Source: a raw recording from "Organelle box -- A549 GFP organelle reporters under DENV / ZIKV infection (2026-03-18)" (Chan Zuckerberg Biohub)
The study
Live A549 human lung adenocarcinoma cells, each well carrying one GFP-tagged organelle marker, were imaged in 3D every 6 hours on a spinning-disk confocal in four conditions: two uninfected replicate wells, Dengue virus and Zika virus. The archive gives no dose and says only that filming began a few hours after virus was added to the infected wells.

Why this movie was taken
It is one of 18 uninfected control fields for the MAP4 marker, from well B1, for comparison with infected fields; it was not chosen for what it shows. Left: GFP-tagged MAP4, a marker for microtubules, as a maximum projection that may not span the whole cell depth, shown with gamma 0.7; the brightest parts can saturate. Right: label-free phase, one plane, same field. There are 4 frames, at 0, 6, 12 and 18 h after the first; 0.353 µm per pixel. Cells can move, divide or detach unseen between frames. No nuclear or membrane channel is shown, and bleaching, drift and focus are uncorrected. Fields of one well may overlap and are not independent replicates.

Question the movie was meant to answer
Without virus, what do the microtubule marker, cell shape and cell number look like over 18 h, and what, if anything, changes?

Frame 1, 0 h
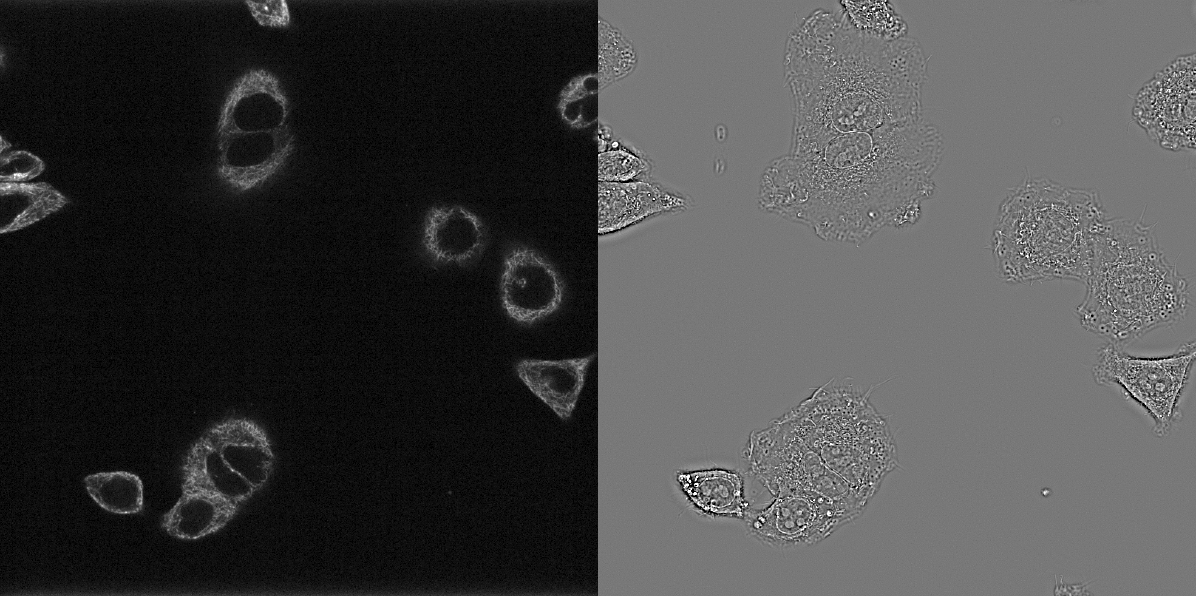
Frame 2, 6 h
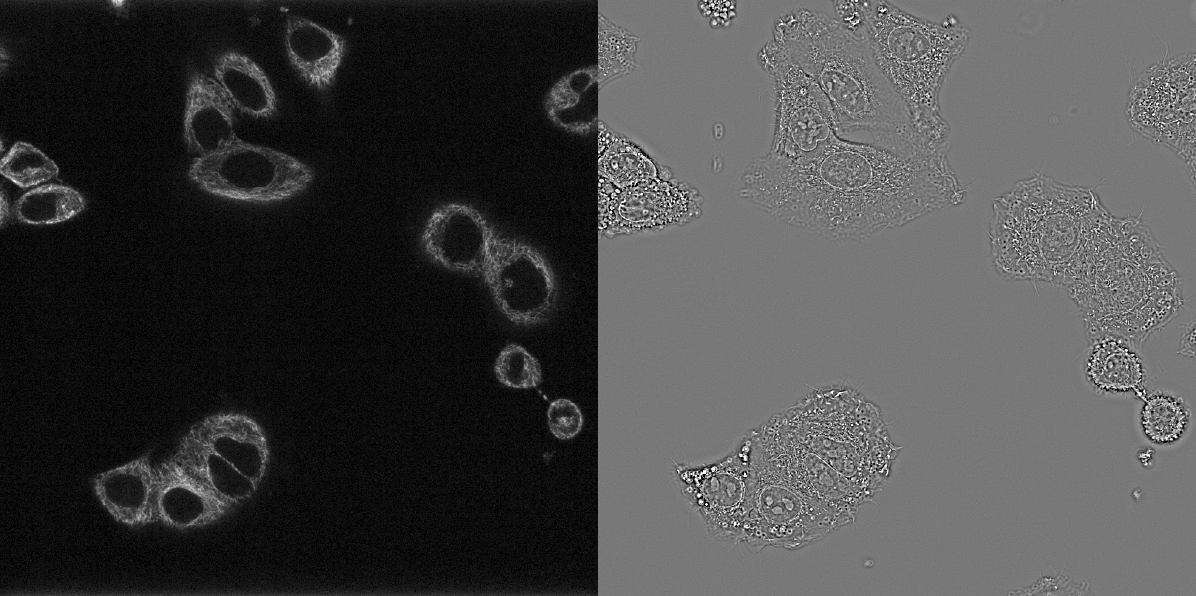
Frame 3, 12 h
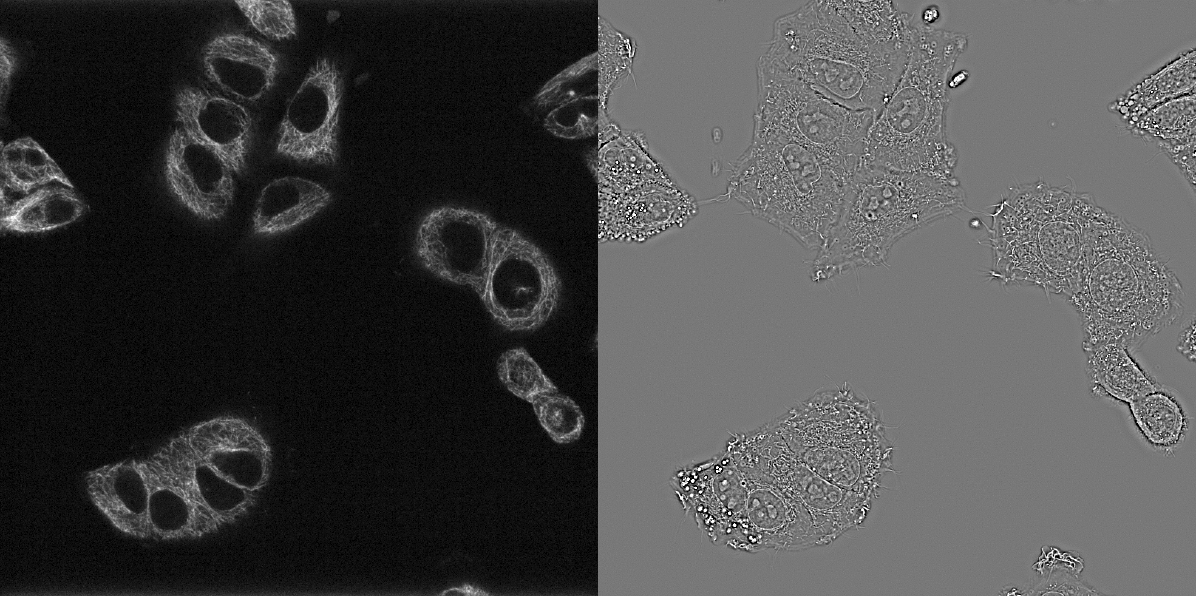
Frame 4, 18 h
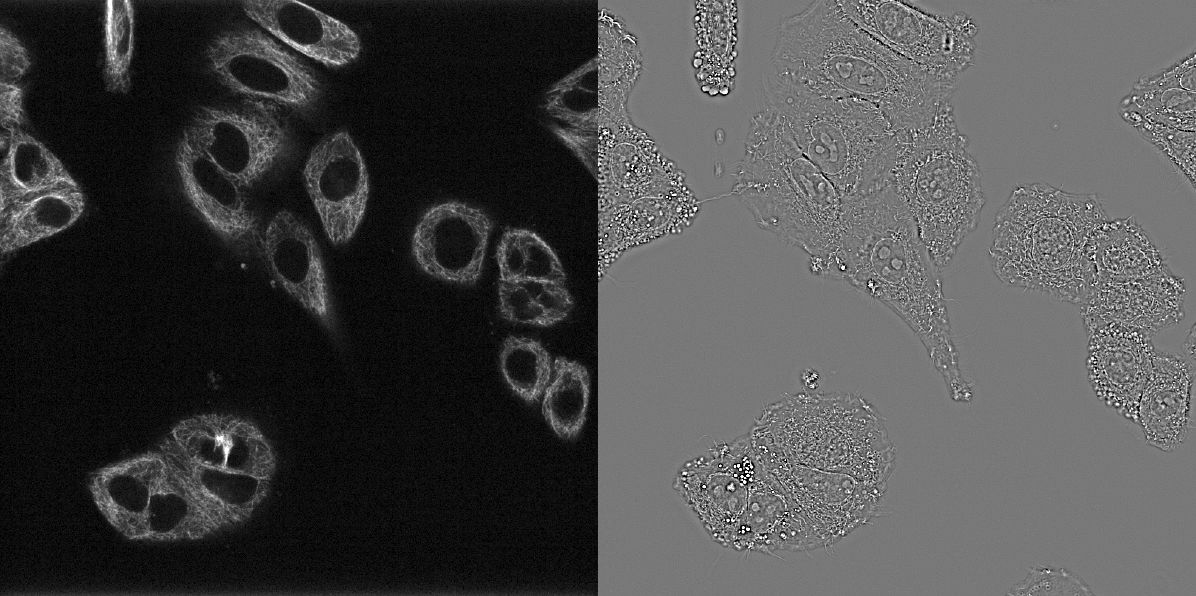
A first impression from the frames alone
Long-lived MAP4 focus over an interphase nucleus, followed by probable daughters with strand-crossed nuclei. The frames show a small ring-like MAP4 focus over the nucleus at 0 and 6 h, drawn out and branched at 12 h. At 18 h two smaller cells occupy the site, and MAP4 strands cut across their dark nuclear regions. Prophase lasts minutes, so it cannot explain a structure present at three timepoints. A microtubule-filled nuclear invagination, or a centrosome lodged in a pit, fits better. The inference of interest is that a nucleus deformed before mitosis gave rise to daughters that are also lobed. This would mean either that the cause of deformation (microtubule or centrosome force, weak lamina) is inherited, or that segregation went wrong. Other nuclei in the pair's surroundings are smooth, so this is a cell-specific feature, but the lineage is inferred across a 6 h gap.

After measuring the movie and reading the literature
Microtubule foci in A549 nuclei, inheritance untested
A small ring of microtubule marker sits within one cell's nuclear area for at least six hours before the cell probably divides into two with strand-crossed nuclei; similar foci occur in other control fields, and whether the deformation is passed on cannot be tested from this one case.

What cannot be tested comes first. There is no z-stack, DNA, lamin or centrosome label, and the division falls in a 6 h gap. Cause, mechanism and inheritance are therefore untested.

What is seen: the marker normally leaves the nucleus as a dark oval. In the right-hand cell of the mid-right pair, that oval contains a small ring at 0 and 6 h and a branched streak at 12 h, 21-25 standard deviations above the rest of the nuclear area. It is neither noise nor saturation. Between 6 and 12 h it switches to the opposite side of the nucleus, so persistence is firm for 6 h and only likely for 12 h. At 18 h two cells occupy the site, with dark areas of 814 and 679 px against 1816 px before, while the neighbour is unchanged. Division is very likely. Strands cross both dark areas, though in phase the upper outline looks single.

The focus is not peculiar to this cell. An automatic test finds an inner MAP4 feature in 64 of 582 nuclear views over six movies, 48 of 350 in uninfected fields; a stricter test finds a feature detached from the rim in 12 of those 350, 10 of them outside the main movie. Both are rough and count cells repeatedly. Two cells in another field of the same well keep a focus over three timepoints. A microtubule-filled pit, perhaps with the centrosome in it, fits best. The maximum projection could instead put a centrosome lying above or below the nucleus inside its outline; this is the main rival.

Inheritance rests on one inferred lineage. Of five other scorable pairs judged recently divided by eye, three had crossed or notched nuclei. One of them, in this field, came from a mother without a discrete focus and had smooth nuclei at 18 h, so crossed nuclei after mitosis need no focus in the mother. Two results go against calling the 18 h nuclei ordinary. Those three pairs are still rounded, while the two more spread pairs are smooth; and the 18 h solidities, 0.81 and 0.73, are matched or undercut by only 10 and 2 of 313 dark regions in the three other uninfected fields. A passing post-mitotic state stays likelier than an inherited defect, but only moderately.

The record has no paper. The nearest work opened, a review (PMC9243388), describes microtubules inside nuclear invaginations, pushing by cytoskeleton or centrosome, and invaginations left by nuclear reassembly. Perturbation studies report related shapes (PMC12174318; PMC4350100), and one finds nocodazole without effect on nuclear shape in another cancer line (PMC11647624). What is left as new is one more example of a known structure in live A549 cells.

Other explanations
1. Centrosome and aster above or below an intact nucleus, no pit: about 30%; the 12 h streak could be a late-G2 centrosome. A z-stack would decide. 2. Two unrelated structures, ring at 0-6 h and streak at 12 h: about 35% (overlaps the other readings); position flips and shape changes. 3. Inherited deformability: about 8%. For: both daughters crossed, unusually low solidity. Against: a mother without a focus also gave crossed nuclei that resolved; one lineage only. 4. Segregation error or micronuclei: about 7%; no DNA label; strands do split the MAP4-free area, but the upper phase outline looks single. 5. Prophase: rejected for 0-6 h, possible at 12 h only. 6. Noise, saturation, neighbour overlap: rejected. 7. Projection: cannot create the focus, but could place a structure lying above or below the nucleus inside its outline; this remains open and is rival 1.

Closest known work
Nearest: PMC9243388 (opened in passages), review of the nucleoplasmic reticulum: type II invaginations can hold microtubules, may be pushed in by cytoskeleton or centrosome, or be left by incomplete resolution at nuclear reassembly. Same structure and proposed causes; not this cell line, label or time course. PMC12174318 (opened in passages): microtubule-dependent invaginations in MEFs with BRCA1 loss and PARP inhibitor. PMC4350100 (opened in passages): YB-1 knockdown lobulates nuclei at G1 via mislocalised microtubules; a perturbation. PMC11647624 (opened in passages): vimentin at nuclear concavities in MDA-MB-231, with TGFβ-induced dysmorphia in A549; nocodazole did not restore MDA-MB-231 shape, against microtubules as cause. PMC13761373 (opened in passages): nuclear blebs form within 12 h after mitosis and many last until the next; herniations, not pits. PMC12863304 (opened in passages): paclitaxel deforms interphase nuclei. PMC10076026 (abstract only): microtubules oppose actomyosin-driven invaginations. Left as new: only one further example, in live MAP4-GFP A549 cells.

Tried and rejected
The first detector missed the 0 and 6 h foci; the convex-hull version recovers all three but mixes foci, notches and some false positives (e.g. main f1, boundary between two nuclei), excludes 20 regions as merged, and counts the same cells in several frames. The stricter rim-detached test in turn misses the 0 h focus and flags some diffuse or linear signals, so it is a rough rate. Eight candidate pairs were chosen by eye: the pair in question, 5 scorable others, and 2 left out (other4 f2, nuclei not visible in telophase; other5 f3, division uncertain). A check noise statistics for 12 h were contaminated by cytoplasm and are unused. Phase texture cannot decide whether there is an invagination. My first version called crossed daughters simply ordinary; checks do not support that strength and it is withdrawn. No infected-versus-control claim (one field per virus).

